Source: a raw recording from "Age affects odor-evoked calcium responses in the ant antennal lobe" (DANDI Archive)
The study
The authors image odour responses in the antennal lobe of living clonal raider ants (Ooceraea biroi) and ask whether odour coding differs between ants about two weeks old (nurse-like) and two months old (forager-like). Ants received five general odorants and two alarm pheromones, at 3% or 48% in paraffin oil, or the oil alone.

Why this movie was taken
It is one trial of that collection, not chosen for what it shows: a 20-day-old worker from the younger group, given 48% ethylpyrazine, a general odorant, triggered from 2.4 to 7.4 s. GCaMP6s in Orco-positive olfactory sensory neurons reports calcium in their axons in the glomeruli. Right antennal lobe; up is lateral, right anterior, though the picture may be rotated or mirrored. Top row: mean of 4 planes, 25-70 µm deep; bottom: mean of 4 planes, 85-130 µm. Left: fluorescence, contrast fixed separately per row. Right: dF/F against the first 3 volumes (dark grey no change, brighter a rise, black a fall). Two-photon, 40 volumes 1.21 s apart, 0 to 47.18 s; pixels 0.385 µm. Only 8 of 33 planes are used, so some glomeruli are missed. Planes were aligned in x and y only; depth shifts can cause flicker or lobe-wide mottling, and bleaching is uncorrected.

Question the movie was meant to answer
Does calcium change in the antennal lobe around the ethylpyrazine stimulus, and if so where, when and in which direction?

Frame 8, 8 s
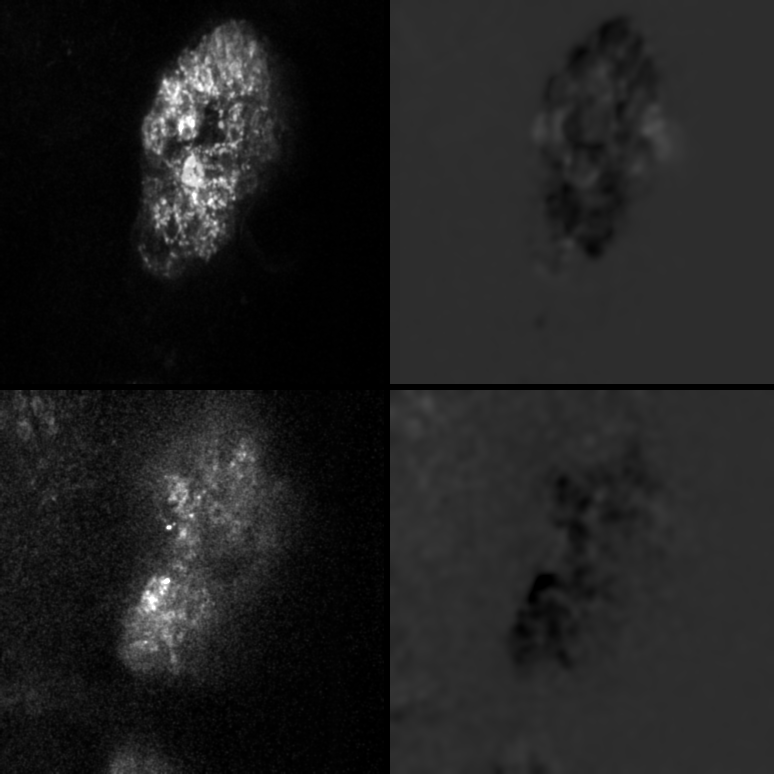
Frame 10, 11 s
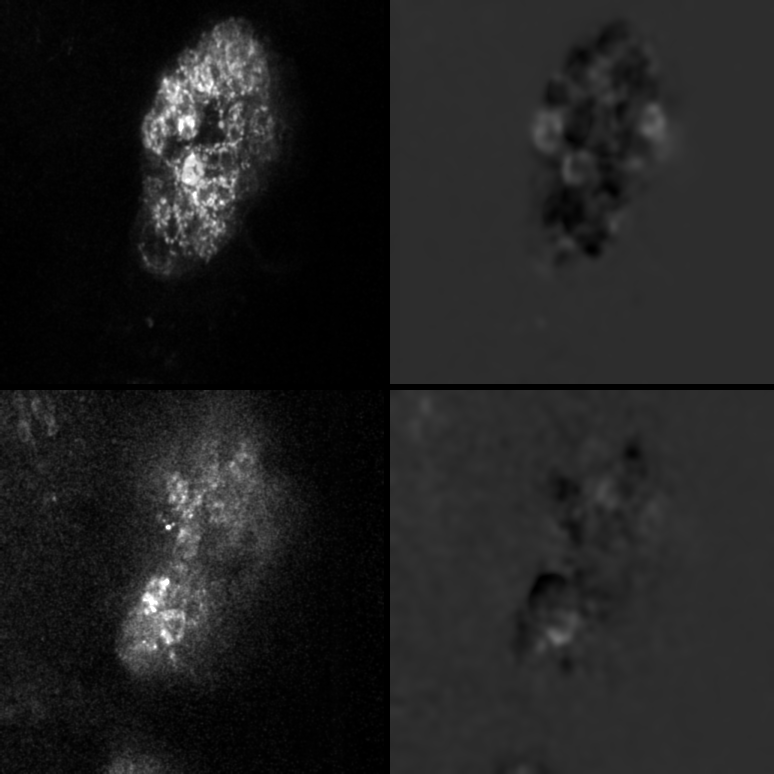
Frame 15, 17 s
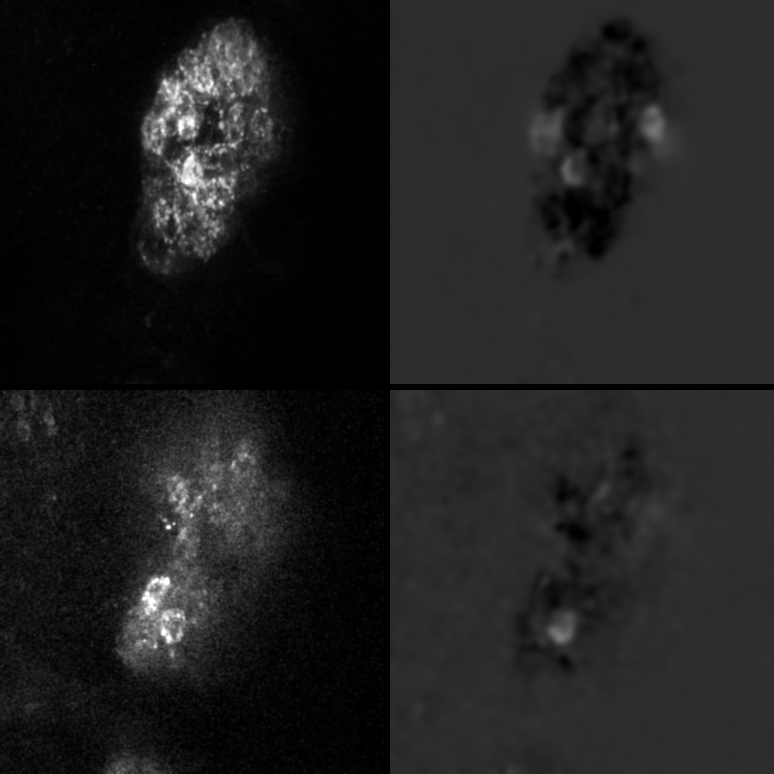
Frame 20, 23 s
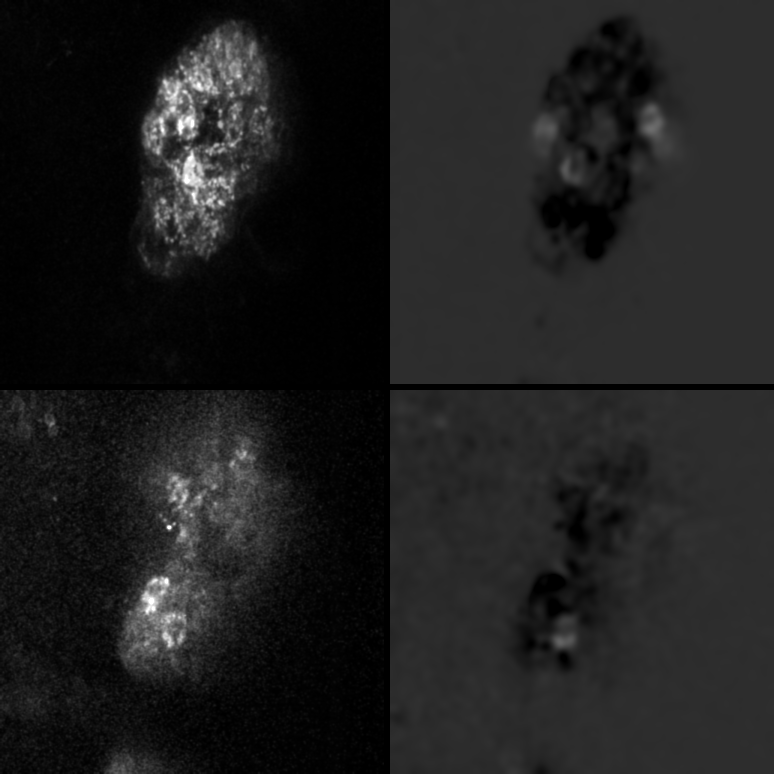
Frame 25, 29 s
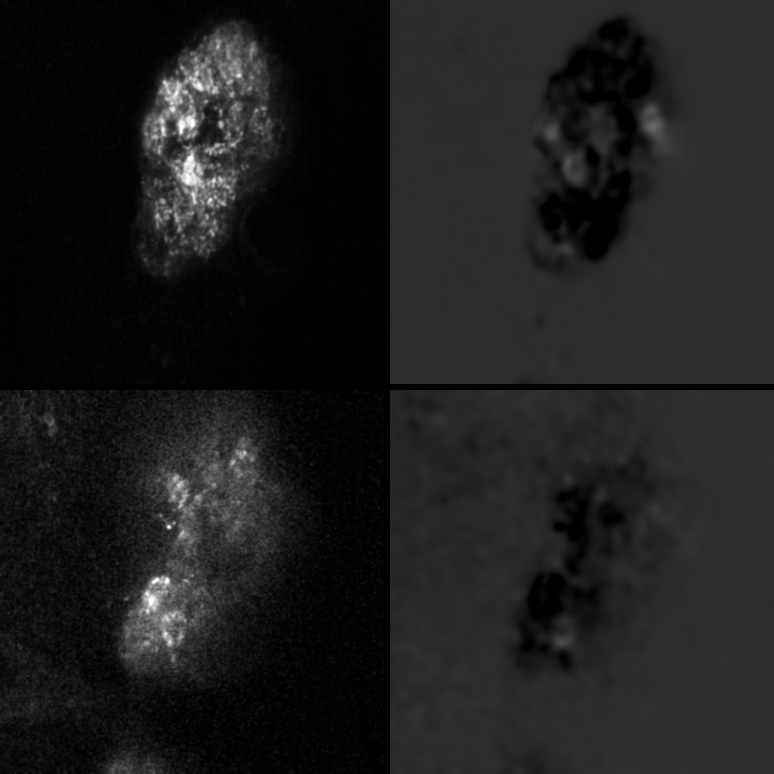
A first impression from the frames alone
One glomerular input stays raised for about 40 s after the trigger while another fades in about 22 s. Seen: the anterior-edge axons start to rise near 6 s, peak about a third above baseline near 17 s, and are still about 19% up at 47 s, although the shallow lobe as a whole has dimmed by about 21%. The posterior site rises to a little under 20% and is back at its starting level by 29 s. Established: GCaMP6s decay alone usually takes seconds at most, and both sites carry the same indicator. Inference: different receptor affinities for residual odour, receptor-specific after-firing, or calcium release from terminal stores could set a different duration for each input. A lasting depth offset at the lobe margin is the main rival.

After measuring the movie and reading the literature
One smell signal outlasts another in ants
After a 5-second ethylpyrazine puff, smell-nerve endings at one spot on the front edge of the ant's antennal lobe stayed brighter than their surroundings to at least 40 seconds in 4 of 4 recordings from three ants, while a spot at the back lost more of its signal without clearly returning to rest; the cause, including leftover odour, is untested.

The decisive controls, oil-only, 3% odour, three-dimensional registration and an odour sensor, could not be run. What follows concerns when two inputs are active, not why.

Receptor neurons of one type send axons to one glomerulus, so neighbouring patches report different receptors. In this recording an anterior patch starts to brighten at about 6 s and is still 21% up at 42-45 s while its surroundings have lost 20%; a posterior patch rises 17% and ends 8% below its start. Much of that last fall is bleaching. Against its neighbours the posterior patch is still 12% up at 33-40 s. So the anterior input holds and the posterior one loses about two thirds, but does not switch off. A central patch also holds, less safely.

The anterior persistence is the strong part. In 4 of 4 ethylpyrazine movies from three ants its level at 33-40 s (34-60%) exceeds every placement of the same shape in non-responding tissue. At the matching position in one alarm-pheromone trial of the same ant little happens.

The difference in duration is weaker. The sign agrees in 4 of 4, and pooling by ant gives p=0.0002, or 0.017 without this movie, but overlapping patches make these optimistic. Alone, 2 of 4 movies are clear; the same-ant repeat is not (p=0.26), because its anterior patch falls too. An earlier disc-based test supported only this movie, and with a lobe-wide reference the posterior fall here is within the drift range.

Could the processing have made it? Averaging four planes 15 µm apart, aligned only sideways, turns a depth shift into local brightening, and a dim lobe edge is where that would happen. Tissue does shift, and in two other movies anterior fluctuations follow structural change closely. Size, repeated place and odour dependence make this unlikely as the whole cause of the anterior plateau, but it can alter the difference. Averaging may also mix glomeruli, so 'one input' is inferred. The 47 s excerpt hides when the anterior signal ends.

Cause is untested. Lingering odour at 48% is the simplest; continued firing and calcium stores would look alike. The nearest opened paper, PMC5960692, already shows prolonged, glomerulus-specific calcium in fly receptor axons; PMC3226658 shows odour-specific durations that depend on calcium stores. The source paper reports a slower 3-hexanone decline in one glomerulus of old ants; its figures were not viewable. What is left as new is a reproducible anterior ethylpyrazine plateau in three young ants: a new case of a known kind.

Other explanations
1) Lasting depth offset at the lobe margin (about 15% as the main source of the anterior plateau). For: structural correlation falls from 0.98 to 0.88; disc patches drift with sd about 10%; a late rise at the lower posterior edge looks like drift; the planes cannot be registered in z here. Against: anterior level exceeds every shape-matched placement in 4 of 4; margin sectors at 20-100 degrees fall in the main movie; the deep panel at the same position is +13-15% in the main movie, not a loss, though +2/-3, +2/0 and -7/-9% elsewhere, so this check is weak. Frame-to-frame anterior changes do not follow structural correlation in the main movie (r=0.01), but do in others (0.39, -0.77, -0.68), so motion does enter those traces. 
2) Bleaching and drift explain the posterior fading, with equal true durations (about 30%). For: 2 of 4 single-movie tests null-like; the raw return to zero is largely bleaching. Against: locally corrected sign 4 of 4 and pooled test. 
3) Indicator decay: both sites carry GCaMP6s (established), but a stronger response could decay more slowly through indicator saturation; not tested. 
4) Residual odour: a cause, not a rival to the observation; not excluded.

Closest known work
Nearest: PMC5960692 (opened): fly Orco axon calcium, odour- and glomerulus-specific dynamics, medians 25% on, 44% off, 27% prolonged after 10 s odours. Same: receptor terminals of different glomeruli outlast odour to different extents. Differs: fly, odour measured by photoionisation detector, most positive responses at baseline within a 20 s recording, post-odour patterns not reproducible across trials. 
PMC3226658 (opened): fly receptor terminals, 5 s odours, response duration odour-specific and reduced when calcium-store channels are reduced. Differs: bioluminescent probe, compares odours, not glomeruli. 
PMC9925048 (opened): locust receptor neurons show four spike motifs depending on neuron and odour; electrophysiology, 1-4 s pulses. 
PMC11265976 (opened): source paper. 
The earlier ant study it cites (ref. 18) was not open at the id I tried, so not checked. 
Left as new: the anterior ethylpyrazine plateau in ants, seen in 4 of 4 movies, and its contrast with the posterior input, clear alone in 2 of 4.

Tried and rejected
Saturation and sideways motion as causes. ROI selection bias: ROIs redrawn on 19-25 s and 29-31 s frames keep the order in 4 of 4, but the gap shrinks (late/early ratios in the last selection: anterior 1.14, 0.84, 1.24, 1.04; posterior 0.59, 0.64, 0.90, 0.91), so part of the posterior fall is selection. Ring width varied: posterior remainder 10-20% in main. The 42-45 s window of the same-ant repeat was dropped because structural correlation falls to 0.18. With the lobe-wide reference, posterior change is beyond the disc null's 2.5th percentile in 2 of 4 at best and not in the main movie (-16 against -18.9 points): counts against. The central position rises 18% late in the 4-methyl-3-heptanol trial, so the central plateau is unsafe. Searches 13-16, 19-21, 26, 27, 31 gave no listed paper on glomerulus-specific ethylpyrazine decay in ants.

